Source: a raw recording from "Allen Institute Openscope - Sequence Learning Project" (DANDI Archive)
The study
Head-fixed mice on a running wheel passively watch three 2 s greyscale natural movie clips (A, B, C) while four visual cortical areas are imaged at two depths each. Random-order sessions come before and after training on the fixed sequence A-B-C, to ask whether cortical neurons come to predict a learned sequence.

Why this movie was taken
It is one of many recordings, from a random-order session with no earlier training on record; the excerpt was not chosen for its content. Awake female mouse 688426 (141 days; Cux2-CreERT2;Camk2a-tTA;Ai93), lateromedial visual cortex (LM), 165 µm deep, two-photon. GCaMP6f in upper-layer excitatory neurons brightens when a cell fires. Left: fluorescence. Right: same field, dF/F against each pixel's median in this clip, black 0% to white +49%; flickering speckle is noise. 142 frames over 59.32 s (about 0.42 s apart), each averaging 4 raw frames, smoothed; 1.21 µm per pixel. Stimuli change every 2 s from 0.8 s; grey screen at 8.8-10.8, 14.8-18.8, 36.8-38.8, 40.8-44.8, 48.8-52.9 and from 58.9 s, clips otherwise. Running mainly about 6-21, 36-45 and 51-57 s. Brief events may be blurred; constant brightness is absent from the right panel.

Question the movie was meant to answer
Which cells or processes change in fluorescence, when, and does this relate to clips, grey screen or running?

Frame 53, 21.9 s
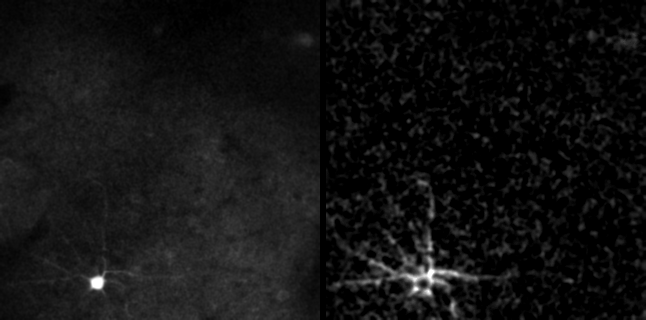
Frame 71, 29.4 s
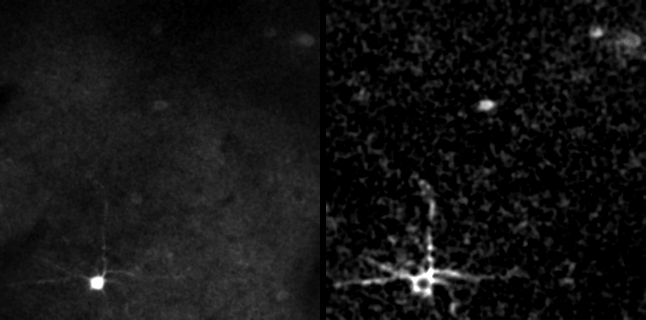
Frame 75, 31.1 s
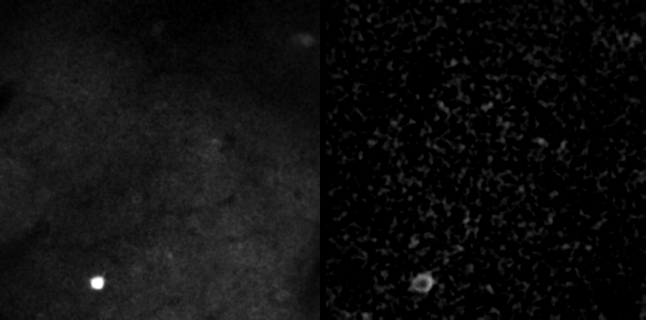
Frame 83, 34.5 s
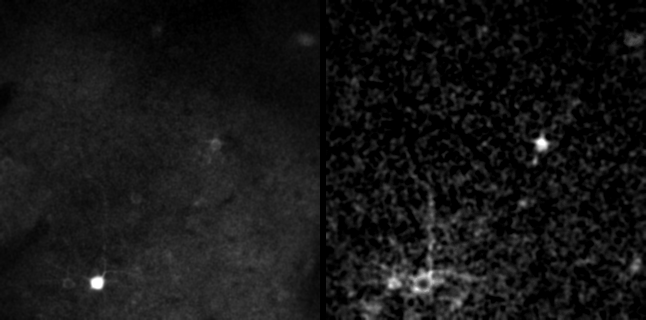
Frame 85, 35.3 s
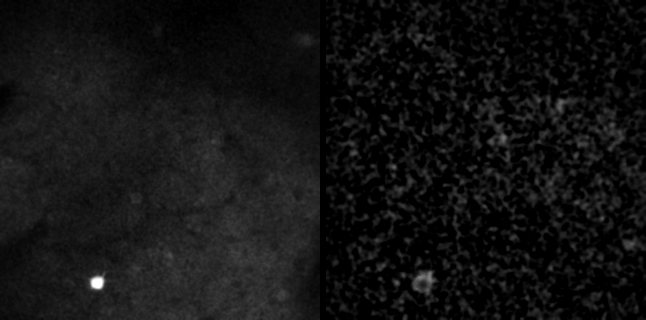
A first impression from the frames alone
A small group may fire together twice, once in grey while running and once in a clip at rest. Frames: at 34.5 s the ring-shaped neighbour, the central-right neuron and the bright neuron rise together. At 18.5 s a cell at the neighbour's position is raised again, with the central-right neuron also lit, and the notes date the start of the bright soma's slow brightening to 18.5-19.8 s. The notes treat 34.5 s as a single coincidence and do not record the neighbour at 18.5 s. Inference: the same members recurring in opposite stimulus and running states would fit an intrinsic ensemble or shared local input rather than a clip response. Two occurrences among many cells could be chance.

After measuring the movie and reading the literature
Two distant neurons coincide twice, perhaps by chance
Two faint neurons about 245 micrometres apart in mouse visual cortex lit up together twice in one minute, but the bright third cell joined only once, and the two cells' five events in the same field four days later never coincided.

The test this claim needs, coincidence over the whole session split by stimulus and running, could not be run: only one-minute excerpts were supplied. What follows rests on two minutes of one field.

The first reader saw a faint ring-shaped cell, a centre-right cell and a very bright neuron fire together twice, and proposed an intrinsic ensemble. All three rise together in 1 of the 2 claimed events. In the first, the bright neuron's unsaturated soma was at its minimum and its dendrites flat. The soma climbed only from 18.9 s and the dendrites from 21.5 s. In the second, its weak dendrite event is one of 11, and a random frame falls near one of these 22% of the time.

The other two cells do coincide, in 2 of the ring cell's 2 events and 2 of the centre-right cell's 4, within one 0.42 s frame. They have somatic outlines. Dendrite bleed and lateral motion do not account for them. Axial motion was checked only by local image correlation, which is ordinary at the event frames. The raw data were averaged four to a frame, so true synchrony and firing order below 0.42 s cannot be seen, and the averaging loosens any coincidence test. A one-minute excerpt also leaves only a handful of events.

Is the pair more than chance? Alone it gives p = 0.007, and pooled with the later movie 2 of 5, p = 0.029. But it was picked from about 1,028 pairs, and 84% of shuffles contain one as correlated. Against chance, six pairs in the field reach that correlation where 1.7 are expected (p = 0.008), and the ring cell's best partner survives the search over partners at p = 0.02. So the field holds some real correlation; whether this pair shares in it is unresolved. Four days later, in the same field, none of 3 ring-cell events met either of 2 centre-right events. That weakens the pairing without settling it.

The centre-right cell may respond to clip A (4 of 13 presentations, p = 0.03 uncorrected). This does not explain the pair, since the first event is in grey and the ring cell shows no such preference (2 of 13, p = 0.32).

I judge chance selection most likely (about 65%, inference), real pair correlation about 28%. The cause is untested. Ensembles active in spontaneous and evoked states, some confined to one session, are already described in mouse visual cortex (PMC8376248, opened), so little would be new. The record is silent on this, and no source paper was found.

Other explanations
1. Real pair correlation (shared input, common state or transient ensemble), about 28%. For: the p values listed above. Against: 0 of 3 later, 244 µm apart, two events. 'Local shared input' is untested.
2. Clip response. The central-right cell has some leaning to A: 4 of 13 A presentations over two movies contain an event, three of them about 0.6 s after onset (55.5 s here; 19.4 and 53.4 s later); label permutation p = 0.03, uncorrected for two cells and four stimuli. This goes against my first impression of no stimulus relation. It does not explain the pair: event 1 is in grey, event 2 is 1.7 s into A, and the neighbour fires in 2 of 13 A presentations (p = 0.32). Under 5% for the pair.
3. Behaviour or arousal: event 1 falls in a loose cluster (6 events in three frames; shuffle 95% level of the maximum is 7) as running slows. The larger burst around frame 98 (10 events, above that level) includes neither cell. Could contribute to event 1 only.
4. Dendrite bleed, motion or averaging: under 3% for existence of the events; see observation.
5. Three-cell ensemble firing twice: contradicted, 1 of 2 events; under 3%.

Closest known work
PMC8376248 (Long-term stability of cortical ensembles, eLife 2021; opened at passages). Same: awake head-fixed mice free to run, two-photon GCaMP imaging of layer 2/3 visual cortex, coactive groups in spontaneous and evoked conditions, pair coactivity tested by circular shifts, cells followed over days, including ensembles confined to one session. Differs: gratings and a static screen, three 5 min sessions per condition per day, statistically defined ensembles. Left as new here: nothing of kind, only one unproven pair in LM with grey and natural clips.
PMC9197391 (abstract opening only, not opened): ensembles in spontaneous and evoked activity; slice mechanism.
PMC11015011 (abstract opening only, not opened): ensembles in awake mouse visual cortex during stimulation, with activated and inactivated cells.

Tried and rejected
Dendrite bleed as the source of the neighbour's events and lateral motion or repeated frames: rejected. A repeating-pair count in all six movies was above shuffle in every one (for pairs with at least 2 matches: main 20 against 9.1; others p 0.05 or less), which speaks for real correlation in these fields; it was given little weight because it kept the bright cell's dendrite ROIs and may count split cells. With dendrites removed the main-movie count is 5 against 2.7, p = 0.13, but the correlation count is still in excess, p = 0.008. My first draft called the later movie decisive and said no other A presentation evoked either cell; both were wrong and are corrected here.

